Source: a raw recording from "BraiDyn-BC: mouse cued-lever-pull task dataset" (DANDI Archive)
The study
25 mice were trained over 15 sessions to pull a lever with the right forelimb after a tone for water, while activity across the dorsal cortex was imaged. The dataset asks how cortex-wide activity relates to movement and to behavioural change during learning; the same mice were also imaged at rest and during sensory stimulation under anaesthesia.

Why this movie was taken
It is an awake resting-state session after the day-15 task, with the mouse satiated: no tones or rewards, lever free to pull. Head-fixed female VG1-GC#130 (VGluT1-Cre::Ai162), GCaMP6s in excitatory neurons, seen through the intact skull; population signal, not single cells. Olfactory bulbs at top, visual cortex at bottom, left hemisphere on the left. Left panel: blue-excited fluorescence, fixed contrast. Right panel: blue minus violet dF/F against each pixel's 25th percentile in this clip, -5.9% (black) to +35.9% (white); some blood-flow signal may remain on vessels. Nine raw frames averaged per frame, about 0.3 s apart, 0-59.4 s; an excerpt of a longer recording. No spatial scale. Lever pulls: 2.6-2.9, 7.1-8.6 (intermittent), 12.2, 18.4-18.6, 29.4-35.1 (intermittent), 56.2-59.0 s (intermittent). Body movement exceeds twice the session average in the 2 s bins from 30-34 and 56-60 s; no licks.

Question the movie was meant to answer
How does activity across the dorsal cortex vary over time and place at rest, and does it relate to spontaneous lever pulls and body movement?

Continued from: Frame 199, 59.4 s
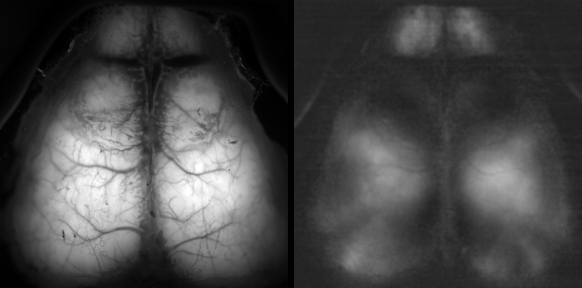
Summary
Glutamatergic neurons of the dorsal cortex report their pooled firing through GCaMP6s calcium signals. Callosal links and shared thalamic and neuromodulatory input probably keep the two hemispheres largely in step. Over the minute, this cortex moved among three kinds of state.

- Bursts: Brief bilateral bursts recruited most of the cortex at 1.2, 6.0, 43.2, 48.3, 49.8 and 52.2 s. Frontal and lateral cortex burst at 4.8, 10.5 and 28.8 s with most visual cortex spared, and posterior visual cortex burst alone at 14.1 and 16.2 s. Most widespread bursts halved within 0.3-0.6 s, but frontal-lateral activity ran from the 48.3 s burst into the 49.8 s wave. Below-baseline phases at 11.7, 44.4 and 53.4 s suggest inhibition and hyperpolarisation, perhaps deepened by residual blood-flow signal.
- Regional activity: Between bursts, activity shifted among regions, such as lateral somatosensory plus retrosplenial cortex at 16.8 s.
- Movement: Probable limb and trunk fields stayed active for seconds at 29.4-35.1 and 56.1-59.4 s while lateral frontal cortex fell to low signal, probably through body feedback plus arousal.

The olfactory bulbs rose with vigorous movement but otherwise fluctuated partly independently, possibly with sniffing.

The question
The movie answers this partly. It clearly shows that resting activity varies within fractions of a second, in mostly bilateral regional patterns with imperfect symmetry. Limb and trunk somatosensory signal followed body movement closely across the thirty 2 s bins (r about 0.93, and 0.78 without the four most active bins), whereas lateral frontal signal did not (about -0.1). The same fields rose in vigorous bouts of two other resting mice of the dataset. Pulls also accompany this pattern: the fields rose around every bout, weakly at 2.6 and 12.2 s and strongly at 7.1, 18.4, 29.4 and 56.2 s. The surrounding map differed, and weaker somatosensory activity came without a pull (41.4 s), so movement size matters more than lever contact. Activity rose before the 18.4, 29.4 and 56.2 s bouts. Four of seven sharp frontal bursts preceded a bout by under 2 s, but those at 42.9 and 52.2 s did not, and another mouse showed no such excess. Pre-pull activity is known for self-initiated pulls [PMC9671502]; here few bouts, one mouse and coarse movement bins cannot establish cause.

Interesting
1. Abrupt bursts. These could be interictal-like discharges or physiological down-to-up or arousal events. Their brevity and rate fit the epileptiform events of some GCaMP6 lines, but those usually spare visual cortex and appeared in only 1 of 12 mice of VGluT1-Cre (Slc17a7-Cre) crosses [PMC5604087]; here maps vary and often include visual cortex. The same mouse showed similar bursts on training day 1, while one other resting mouse had no comparable brief cortex-wide bursts. I am confident of the bursts, not of their cause. Simultaneous local field potentials, pupil and face video, and doxycycline-treated littermates could separate these.

2. A dimmer visual core. At 43.2, 48.3 and 52.2 s, posterolateral visual cortex outshone the core, by far most at 48.3 s (22-26% against 13-14%), and after 43.2 s the core fell below baseline first. Higher visual areas may be recruited more strongly, or primary visual cortex inhibited sooner. The pattern is clear, the area identity moderate and the mechanism unknown. Retinotopic mapping with laminar or interneuron recordings would test it.

3. Bulbs and bursts. The bulbs dropped with the bursts at 1.2, 6.0 and 28.8 s, stayed bright at 4.8 s, had already fallen before 10.5 s and rose through 52.2 s. The same mouse on day 1 showed no average drop, so cortical suppression through granule cells is weakly supported. Sniffing averages near 3 Hz in awake head-fixed mice [PMC3610170], too fast for these frames, so only slow changes in sniffing could appear. Respiration recording, faster frames and silencing of feedback would test this.

